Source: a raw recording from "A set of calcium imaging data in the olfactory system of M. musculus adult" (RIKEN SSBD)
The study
In vivo two-photon GCaMP imaging of the adult mouse olfactory system, from sensory neurons to mitral/tufted (M/T) cells, comparing activity during nasal airflow and during odors.

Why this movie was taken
It is one of a series of repeated trials at airflow rates including 50, 100 and 300 (probably mL/min) in field anterior2; this is rate 50, trial 4, the lowest rate listed here. It shows M/T cell dendrites in olfactory bulb glomeruli in a living mouse; GCaMP variant not recorded. Both panels show the same 509 x 509 µm field, 1.99 µm per pixel. Left: fluorescence in gray, fixed contrast. Right: dF/F against the 0-9 s mean: black no change, red +30%, yellow +80%, white +150% or more, blue -25%, cyan -50%. 104 frames, 0.429 s apart, 0.0 to 44.2 s of a 45 s recording, 3-frame running mean. Airflow onset is not recorded; about 13 s is inferred from other trials in the series, and the end time is not given. There is no breathing trace and no motion or bleaching correction, so tissue shifts can produce false red or blue. Sniffs are not resolved; fast flicker or banding may be aliasing.

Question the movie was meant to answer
Does fluorescence in the M/T dendrites change during nasal airflow at this rate, and if so where, when and in which direction?

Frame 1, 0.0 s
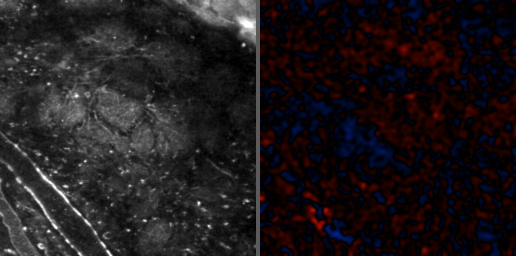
The mitral and tufted cells of this olfactory bulb send apical dendrites up into glomeruli, where each tuft receives glutamate from sensory axons that carry a single receptor type. In the frame, several rounded neuropil patches roughly 60-90 µm across sit side by side near the centre, with fine dendrites running between and around them. Those patches are probably individual glomeruli, and a large vessel with bright walls and a dark lumen runs past them.

GCaMP brightens when dendritic calcium rises, through synaptic input or back-propagating spikes, and dims when ongoing activity falls. In other work, many olfactory sensory neurons also respond to the mechanical push of air, and periglomerular and short-axon cells inhibit mitral/tufted cells. Airflow without added odor could therefore excite some glomeruli and suppress others. This trial tests that at the lowest rate listed.

The tufts are now in their resting state, well before the inferred onset near 13 s. The glomeruli on the vessel side of the cluster are about 4% below their own 0-9 s mean, while the central glomerulus and much of the tissue beyond it are about 3-5% above, which suggests small spontaneous or breathing-linked fluctuations. Paired gains and losses along the vessel wall fit a slight tissue shift better than calcium. No glomerulus is strongly active.

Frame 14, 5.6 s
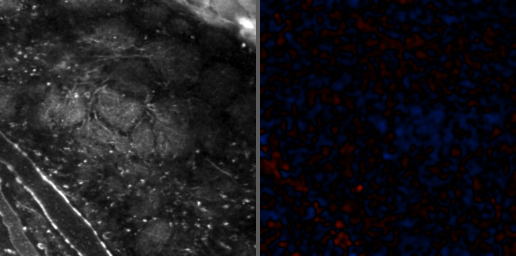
The mitral/tufted tufts stay at rest, with calcium fluctuations of only a few percent that differ between neighbouring glomeruli and do not build up. The vessel-side glomeruli, slightly dim at the start, are back near their mean within a second. The central tuft is then briefly about 5% brighter at 1.3-2.1 s, in a patch whose lower edge follows the glomerular border. That fit suggests a shared change in one glomerulus's dendrites, since tissue shift would more likely leave paired gains and losses at edges.

Tissue on the side of the cluster away from the large vessel dims by about 3% at 2.6 s, recovers by 4 s, and is dim again now by the same amount. This is probably spontaneous or breathing-driven input, aliased by the slow sampling; small focus changes could also contribute. Because it comes and goes before the inferred onset, it is not evidence of airflow inhibition. It sets the range a real response must exceed. The vessel-wall speckle still looks like movement.

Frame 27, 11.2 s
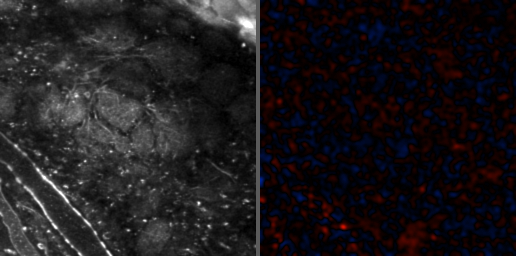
The mitral/tufted tufts are still at rest, and their weak calcium fluctuations now follow individual glomeruli more clearly. The dim glomerulus bordering the central tuft is slightly bright at 6.4 s, slightly below its mean at 8.6 s and up again at 10.3 s. Tissue beside the cluster, dim at 5.6 s, is above its mean at 7.3 s. The isolated glomerulus beyond the vessel falls below its mean at 8.6 s and is above it at 10.3 and 11.2 s.

These swings differ in timing, which favors separate spontaneous or breathing-linked inputs, since all dendrites in a glomerulus share one receptor's axons. Sparse sampling could distort their rhythm. The weak, widespread dimming at 9.4 s coincides with stronger vessel-wall signals, so a small shift or focus change is more likely than bulb-wide inhibition. Nothing builds into a sustained response before the inferred onset; the isolated glomerulus's rise is too small and early to attribute to airflow.

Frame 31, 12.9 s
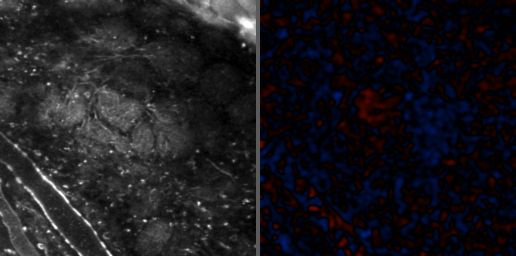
The central glomerulus's mitral/tufted tufts gain calcium at 12.9 s, close to the inferred airflow onset. The rise is well under 30%, strongest in the part nearest the vessel-side neighbours, and follows the glomerulus's rounded border. This fits a shared increase in sensory input, possibly the first mechanical response to air, but it has lasted only one frame and its size is near that of earlier fluctuations. Because each frame averages three, it may include activity from just after 12.9 s.

The faint, dendrite-rich tissue flanking the cluster away from the vessel starts dimming at 12.0 s, is dimmest at 12.4 s and is partly recovered now. Its loss precedes the central rise, so inhibition driven by that glomerulus is unlikely to have started it; a pause in input, as at 2.6 s, is more plausible.

Rises in the isolated glomerulus (11.2 s) and in a dim patch beyond the cluster (11.6-12.0 s) have faded, supporting spontaneous or breathing-linked origins.

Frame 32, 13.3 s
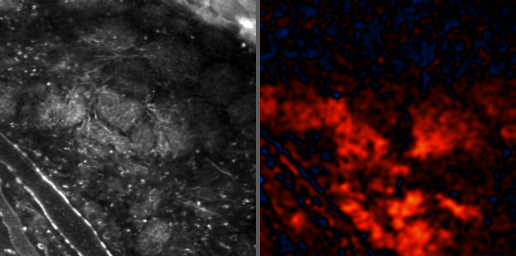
Many mitral/tufted tufts gain dendritic calcium within about one frame, the first response clearly beyond the resting swings. The vessel-side glomeruli, the flanking tissue that was dim at 12.9 s and the isolated glomerulus rise by roughly 20-30%; patches near the isolated one rise slightly more. The central tuft stays about 4% above its mean, no higher than at 12.9 s, and the small glomerulus between it and the isolated one does not change. That selectivity, with gains filling whole glomeruli, favors receptor-specific sensory drive over tissue shift, which is under half a micrometre here.

The rise begins at this same time in five other trials of the field, so it is tied to airflow delivery rather than a chance sniff, although air could also provoke a sniff. Mechanically sensitive olfactory neurons probably release glutamate onto these tufts; in other work, airflow drives sensory axons in about half of glomeruli (PMC13116878).

The straight border above the active region probably means calcium rose partway through a line-by-line scan, so the quiet glomeruli beyond it are not yet shown to be unresponsive. Frame averaging understates the rise and may show it up to half a second early.

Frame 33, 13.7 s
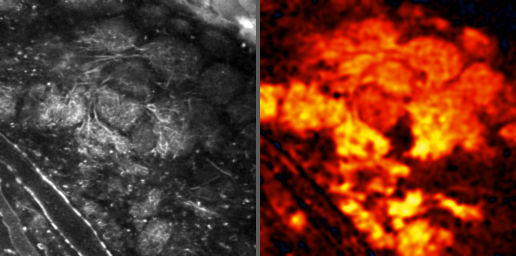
The mitral/tufted response now spreads to most glomeruli in the field, at very different strengths. Tufts on either side of the central glomerulus and in the isolated glomerulus rise by about 60-80%, and their dendrites visibly brighten. The central tuft, nearly unchanged at 13.3 s, joins at roughly 30%. Rounded borders with weaker gaps between neighbours fit glomerulus-specific input better than movement.

Glomeruli beyond the earlier straight border now gain about 30-50%, which supports the scan-timing explanation: they are not unresponsive. Their lower values may partly reflect fewer post-onset frames in the running average, so they cannot yet be ranked against the others.

The small glomerulus between the central tuft and the isolated one is only about 5% above baseline although strongly active neighbours share its scan lines, so scan timing cannot explain it. Its receptor type may be less sensitive to air pressure, its input may be slow, or local inhibition may hold back its excitation; no drop below baseline shows net suppression.

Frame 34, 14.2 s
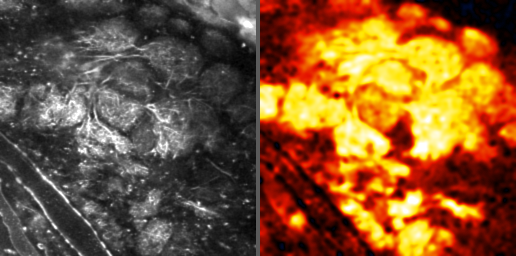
The mitral/tufted response deepens across most glomeruli. Tufts around the central glomerulus now stand roughly 90-120% above baseline, and their dendrites brighten further. The glomeruli beyond the earlier straight border roughly double, to about 75-100%. Their lower values at 13.7 s therefore came at least partly from later scanning and averaging, not weak input. Calcium build-up and GCaMP's slow kinetics probably add to the climb.

Differences between glomeruli remain. The central tuft roughly doubles but reaches only about 60%, unevenly, so its sensory drive is probably weaker or more strongly inhibited. The isolated glomerulus climbs from about 65% to 95%, a smaller step than the roughly 50-point gain beside the central tuft, so its rise may be slowing first through receptor adaptation or local inhibition.

The small glomerulus beside the central tuft is at only about 14%, hardly more than the 12% gain inside the vessel lumen, so stray light from bright neighbours could explain much of it. That small lumen gain also argues against a large field-wide brightness change.

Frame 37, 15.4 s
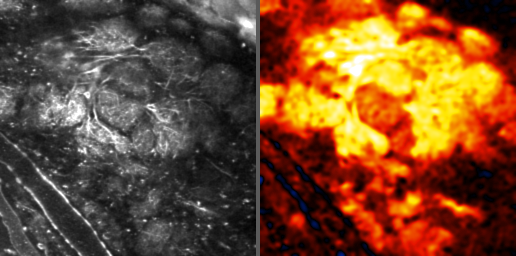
The mitral/tufted response peaks at about 14.6 s and then falls, but glomeruli do not follow one time course. At the peak, tufts around the central glomerulus reach roughly 110-140%; by 15.4 s most are near 70-110%. The central tuft peaks near 80% and drops to about 50%. The isolated glomerulus peaks earlier, near 95% at 14.2 s, and has fallen to 35%. The dendrite-rich tissue away from the vessel stays strongest. Sensory adaptation, feedback inhibition of axon terminals or a passing sniff could each cause the fall; the air is probably still on, because in trials of this field at rates 100 and 300 many tufts stay elevated until about 23.5 s.

The small glomerulus does the opposite, climbing steadily from about 14% to 36% as its neighbours fade, so it responds late. Stray neighbour light would fall with the neighbours and cannot explain this. The same glomerulus peaks at 15.0-15.4 s in five other trials, which makes a chance focus change unlikely. Slower input or release from inhibition is possible.

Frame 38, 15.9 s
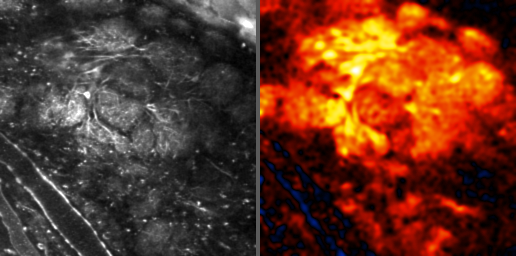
The mitral/tufted response keeps falling in most glomeruli. The large group on the far side of the central tuft drops from roughly 70-95% to 45-60% in one frame interval. That pace approaches the decay of many GCaMPs, so excitatory drive there has probably fallen sharply; frame averaging may even blur a faster drop. Adaptation, presynaptic inhibition or the end of a sniff remain possible.

The dendrite-rich tissue away from the vessel and its thick dendrites fade less, keeping about 80-100%. The central tuft slips to roughly 40%, and the small late glomerulus falls from 36% to about 27%, so its rise has ended.

One rounded cell body where these dendrites converge brightens while its surroundings fade. It may be an external tufted cell still spiking; tissue moves less than half a micrometre sideways, so displacement is a poor explanation, and the same cell peaks near this time in most other trials.

Sparse dips below baseline in unresponsive tissue accompany vessel-wall losses. They are only a few percent and do not show inhibition.

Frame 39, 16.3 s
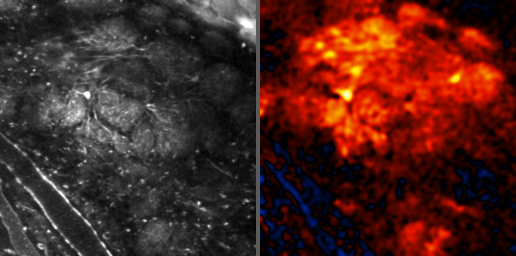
The mitral/tufted response keeps collapsing, and what remains is increasingly local. The large group on the far side of the central tuft halves again, to about 20-30%, while the dendrite-rich tissue away from the vessel drops to about 50%. This near-constant fractional loss per frame looks like GCaMP decay after excitatory drive has largely stopped, although frame averaging prevents a rate measurement.

The central tuft falls less, to just over 30%, and the isolated glomerulus holds near 20%. Both probably still receive some sensory input, so one shared end to the drive does not explain every glomerulus.

The cell body at the dendrites' convergence brightens further, to roughly 140% at its centre, and a second compact spot in the vessel-distant cluster stays near 100% at its centre. Continued spiking is likely, since both keep fixed positions. The weak strip beside the cell body is a separate structure, bright at rest, that has simply lost its gain. Weak sub-baseline patches near the vessel remain poor evidence of inhibition.

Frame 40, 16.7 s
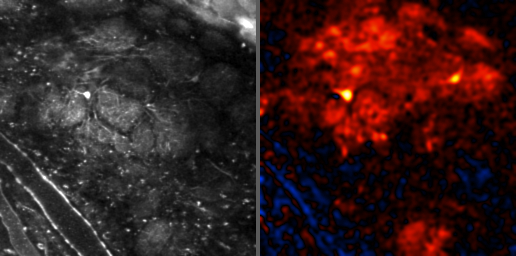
The mitral/tufted tufts keep losing calcium, and their response is now mostly residual. The dendrite-rich tissue away from the vessel falls from about 50% to 25-30%, and much of the large group on the far side of the central tuft is within about 10-15% of baseline. Continued GCaMP decay after excitatory drive dropped explains most of this. The central tuft now slips to about 20%, but the isolated glomerulus fades little, from about 22% to 18%, so weak sensory input probably persists there.

The cell body where the dendrites converge stays near 140% at its centre, and a thin process leading away from it is bright too. A neuron that keeps filling with calcium while its surroundings empty is best explained by prolonged spiking, probably in an external tufted or other juxtaglomerular cell. The adjacent loss lies on a different, resting-bright structure and does not mirror the cell's gain. A compact spot near the far glomeruli also holds near 75-90%.

The large vessel's walls begin to move apart, an early sign that it is widening, so the weak dips along it are probably vascular rather than neural inhibition.

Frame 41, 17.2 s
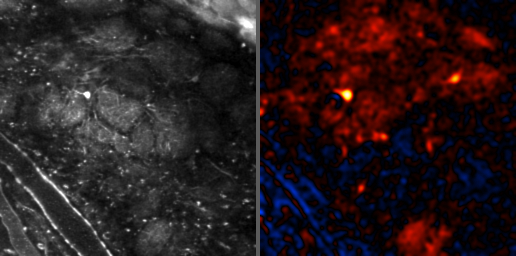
The mitral/tufted tufts are now close to rest in most of the field. The central tuft falls from about 20% to 10%, so its excitatory drive has probably weakened too. The dendrite-rich tissue away from the vessel fades to about 10-15%. The isolated glomerulus still holds near 16%, making persistent sensory input most plausible there.

The small glomerulus beside the central tuft, the late responder, now slips about 5% below baseline across its rounded area. Lateral or feedback inhibition after the response could do this, or loss of ongoing input; its duration will help decide. The large vessel is visibly wider, by about 0.5-1.5 µm, and some dips around it probably reflect that.

The cell body where the dendrites converge stays near 140% while its surroundings roughly halve, so continued spiking remains the best reading. The small dip beside it belongs to the neighbouring resting-bright structure.

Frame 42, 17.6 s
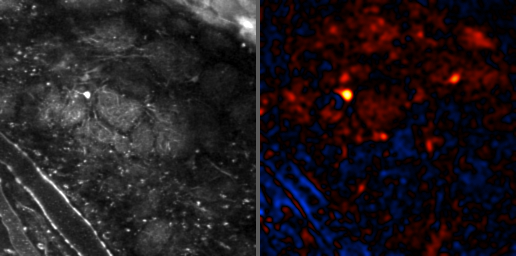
The isolated glomerulus's mitral/tufted tufts abruptly lose most of their remaining calcium signal, from about 16% to 3%. Persistent sensory input there now looks less likely: one brief burst near 16.7 s, spread over three averaged frames, could produce the same plateau and sudden drop. A breath might drive such a burst, though a momentary shift is possible.

The central tuft fades less, keeping about 8% and standing out as a rounded area as its surroundings return to baseline. It may receive weak drive or simply clear calcium slowly.

The small late glomerulus stays about 5-6% below baseline. The large vessel widens further, to about 1-2 µm beyond its resting 42-50 µm, with its two walls moving apart rather than together. That is dilation, not tissue shift, and fits blood flow rising a few seconds after the neural response. Blood-volume changes could contribute to weak dips near the vessel.

The cell body stays near 135% at its centre, so it probably continues to spike.

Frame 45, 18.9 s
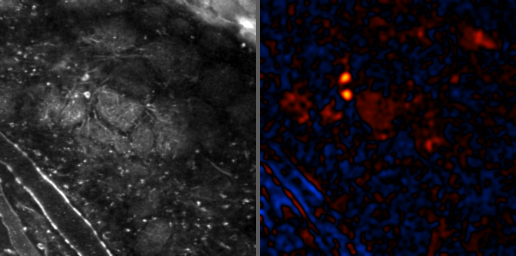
The mitral/tufted response has now ended in most glomeruli, but a few keep weak, sustained activity. The central tuft holds near 7-9% throughout its rounded outline, and a small glomerulus at the far edge of the bulb surface stays near 15%, while most others are within a few percent of baseline. A plateau this long fits continuing weak sensory drive better than slow calcium clearance, so the air probably still reaches some receptors.

Two neighbouring cell bodies at the dendrites' convergence change in opposite directions. The first falls from near 135% to about 75% at its centre, while the second climbs steadily from about 30% to 75%. They are probably external tufted or other juxtaglomerular cells spiking at different times; neither moves, so a sideways shift cannot trade one for the other.

The small late glomerulus remains about 4-5% below baseline. The large vessel stays about 1-2.5 µm wider than at rest, so the losses in its lumen and along its walls reflect dilation rather than focus change.

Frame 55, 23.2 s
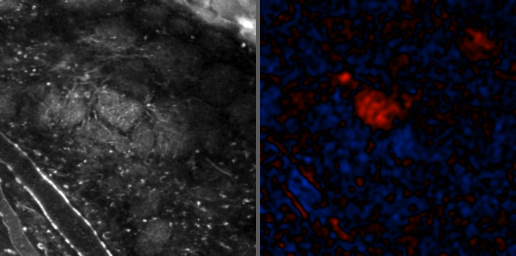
The central glomerulus's mitral/tufted tufts are becoming active again, while most other glomeruli stay near rest. Their calcium signal falls from about 7% to 1% at 20.2 s, returns to about 10% by 21.4 s and reaches roughly 15% at 23.2 s, filling the rounded outline. The drive therefore fluctuates. Repeated sensory bursts, perhaps breath-linked, fit better than slow clearance or a fixed focus offset. The small glomerulus at the bulb-surface edge holds near 13-15% until 22.3 s, then sags to about 9%. Airflow is probably still on, since tufts in the faster-flow trials stay elevated until about 23.5 s.

The small late glomerulus stays 4-8% below baseline throughout, deepest when the central tuft is highest. Lateral inhibition by periglomerular or short-axon cells is plausible, but the dip predates this pulse, so reduced ongoing input fits as well. The vessel slowly narrows again.

The first cell body loses its signal by about 21.0 s. The second stays near 85-90% until 21.4 s, then falls to about 30%, as expected if their spiking ended at different times. A neighbouring spot, bright at rest, sinks about 20% below baseline near 21-22 s and partly recovers, possibly because its own firing pauses.

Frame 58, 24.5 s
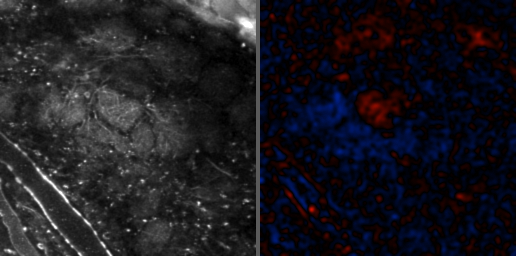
The central glomerulus's mitral/tufted tufts are losing part of their renewed activity, while glomeruli around them sink below their resting calcium. The central signal falls gradually from about 15% to 8% but still fills its rounded outline, which fits weakening, fluctuating sensory drive.

The weak dip, clearest in the small late glomerulus at 23.2 s, extends by 24.0 s through the vessel-side glomeruli and the dendrite-rich group beside the central tuft, at roughly 5-7%, and persists at 24.5 s. The vessel lumen's loss shrinks meanwhile as the vessel narrows, so dilation explains the dip less well. Lateral inhibition from periglomerular or short-axon cells could suppress these tufts' ongoing activity. Reduced sensory input is equally possible, because the air probably stops near this time, and a small focus change is not excluded.

The fibrous glomerulus beyond the cluster, away from the vessel, rises from near rest to about 4% as the central tuft fades, suggesting separate inputs. The second cell body keeps dimming, to about 15%, as its spiking presumably subsides.

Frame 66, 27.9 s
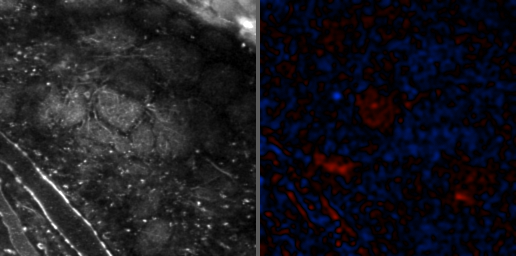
The central glomerulus's mitral/tufted tufts go through another pulse of calcium, and the dim tissue around them does not follow it. The central signal sags to about 5% at 24.9 s, rises to roughly 10% at 25.7-26.2 s, then falls to about 3% at 27.5 s. Recurring sensory bursts, perhaps breath-linked, remain the best explanation, though sampling prevents timing them.

The dip in the dendrite-rich group is already shrinking by 25.7 s, as the central tuft climbs, and the small late glomerulus is again about 7% low at 27.5 s as it falls. This weakens the idea that the central tuft drives lateral inhibition; reduced sensory input fits as well.

The fibrous glomerulus away from the vessel and the one at the bulb-surface edge fade to rest. Instead, an elongated patch between cluster and vessel and a glomerulus-sized area beyond the isolated glomerulus rise by about 5-8% by 27.5 s. The second area barely responded to the air. Both places brighten at about 27-30 s in five other trials, so this is probably a delayed consequence of the stimulus, neural or vascular, not chance activity. The second cell body is silent by 25.7 s, and the resting-bright spot near it stays about 15-20% low.

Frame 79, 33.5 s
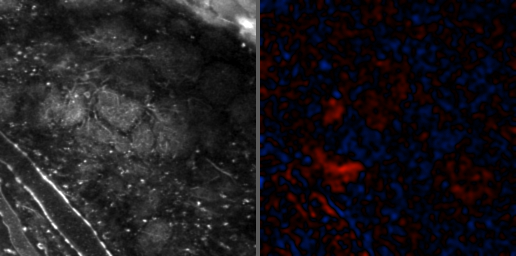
Individual glomeruli now take turns becoming weakly active rather than responding together. The central mitral/tufted tufts pulse again to only about 5% at 29.6-30.5 s, sink to about 1% by 31.8 s and stand near 3% at 33.5 s. The isolated glomerulus rises to about 6% at 32.6-33.0 s but is near rest a frame later. The area beyond it, which rose last, peaks near 8% at 28.3 s, fades and partly returns by 33.5 s. Part of the glomerulus across the dendrites' convergence joins only in the last second, at about 10%. These mismatched timings suggest separate, fluctuating inputs; the air has probably been off since about 23.5 s, so sustained mechanical drive is unlikely to explain them.

The elongated patch beside the vessel instead holds near 12%, up to 20% in its core, and spreads slightly. It is elevated over the same period in other trials, so a slow after-effect of the stimulus is likelier than random focus drift, though vascular change could contribute.

The small late glomerulus's long dip has ended by 28.7 s, while the vessel-side glomeruli stay about 3-5% low. Central pulses therefore occur without suppressing it.

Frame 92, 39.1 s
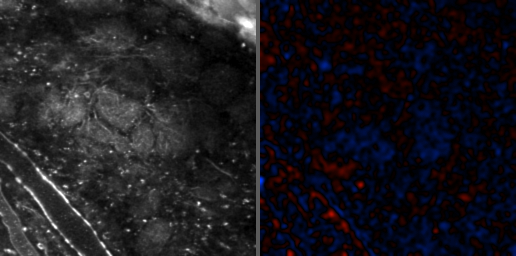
The mitral/tufted tufts settle toward rest, and the scattered activity of the last note mostly dies out without another shared response. The bright part of the glomerulus across the dendrites' convergence keeps a weak signal until 34.3 s and is silent by 35.2 s. The central tuft, near rest at 35.2 s, rises only about 3% at 36.0 s, a change no larger than its resting swings. The area beyond the isolated glomerulus peaks near 7% at 33.9 s, dips to about 2% at 35.2 s and returns to about 5-7% at 36.0-36.9 s before fading. Occasional weak input probably continues there, but one coincidence does not show shared drive.

The elongated patch beside the vessel falls from about 12% to 4-5% by 35.2 s and then lingers. The paired gains and losses along the vessel wall, a drift of under half a micrometre, persist meanwhile, so fading local activity now looks likelier than displacement.

Dips of roughly 4-6% remain in vessel-side glomeruli and shift among neighbours, with the central tuft up or at rest. Reduced ongoing input, slight bleaching or focus drift fits better than inhibition driven by that tuft.

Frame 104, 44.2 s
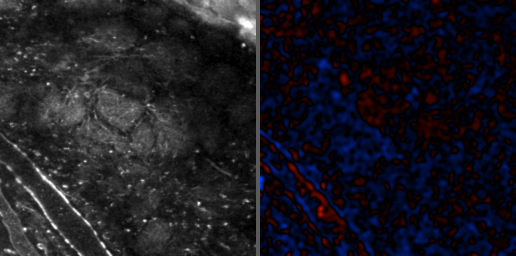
The central glomerulus's mitral/tufted tufts show one more weak calcium flicker before the recording ends. After a field-wide dip at 40.8 s that lowers them by about 4%, they edge up at 41.6 s, reach about 5-6% at 42.5 and 43.3 s with a sag between, and return to roughly 3% by 44.2 s. This barely exceeds their resting swings. The small late glomerulus rises with them to about 5% at 42.5-42.9 s but fades sooner, further weakening the idea that central activity inhibits it. A brief, partly shared input is possible. The dip at 40.8 s could be a pause in input or a focus change. The area beyond the isolated glomerulus brightens by about 4% at 41.6-42.0 s, on its own timing.

Overall, this trial shows a fast, widespread calcium increase from about 13.3 s, largely over by about 18 s, then weak local activity. The onset recurs at the same time in five other trials, so it is locked to the airflow stimulus, though mechanical drive and a sniff provoked by the air cannot be separated. A large vessel widens after the response. Suppression is unproven.

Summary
Mitral and tufted cells send apical dendrites into glomeruli, each fed by sensory axons sharing one receptor type, while local interneurons limit their excitation. GCaMP reports the resulting dendritic calcium.

From 0 to about 13 s the tufts rested, with fluctuations of a few percent differing between glomeruli. At 13.3 s calcium rose in many glomeruli within about one frame (true onset may be up to half a second later, because frames are averaged). By 13.7 s most had joined, and the response peaked near 14.6 s at about 110-140% in the strongest tufts. The central glomerulus reached only about 80%, and a small neighbour rose late, to about 36% at 15.4 s.

Most tufts then declined steeply, nearing rest by about 18 s. Two cell bodies stayed bright longer, and a large vessel widened by about 1-2.5 µm from roughly 17 s, then slowly narrowed. A glomerulus at the bulb-surface edge stayed near 10-15% until about 25 s, and the central one pulsed to 10-15% near 21-26 s. From 27 s two other areas brightened by about 5-12%. No second widespread response occurred.

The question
Yes: fluorescence rises across most visible glomeruli, by very different amounts (13.3-15.4 s; see 13.7 s), against about 12% in the vessel lumen. The rise is fast and transient, with weak remnants at 16.7 s.

The link to airflow is strong: the rise starts at the same time in five other trials of this field, at rates 50, 100 and 300, with a similar peak. At 100 and 300 many tufts stay elevated until about 23.5 s, much more at 300, so air probably also continued here while most tufts fell to rest. At this rate the response therefore looks like an onset transient with little sustained part. Receptor adaptation, inhibition or a sniff provoked by the air could cause that; without airflow and breathing traces they cannot be separated. Suppression is unproven: later dips are only about 4-8% and could reflect reduced input, blood-volume change, focus or bleaching.

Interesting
1. The small glomerulus beside the central tuft is nearly silent at 13.7 s and rises as its neighbours fade, then stays 4-8% below baseline for most of 17-27 s. Its input may be slow or initially inhibited. Confidence in the delay is high, because it peaks at 15.0-15.4 s in five other trials; the cause is unknown. Faster imaging and GABA receptor blockers would test it.

2. A cell body at the dendrites' convergence, a faint ring at rest, is near 140% at 16.7 s with a bright process, while tufts fade; a neighbour peaks near 21 s. They are probably juxtaglomerular cells with prolonged spiking. Confidence in real activity is high, since tissue moves under half a micrometre and the first cell peaks at about the same time in four of five other trials. Cell type is unknown; targeted recording and markers would help.

3. The large vessel's walls move apart after the response, and the widening is larger at higher flow, up to about 6 µm. This is probably neurovascular coupling, though a body-wide arousal response is possible. Confidence in widening is high. A plasma dye and blood-pressure recording would test the cause.

4. An elongated patch beside the vessel and an area that barely responded to air both brighten at about 27-30 s in every trial examined. They may show a slow after-effect of the stimulus ending, neural or vascular. Confidence is high for the timing, low for the cause. Varying the airflow duration would test it.

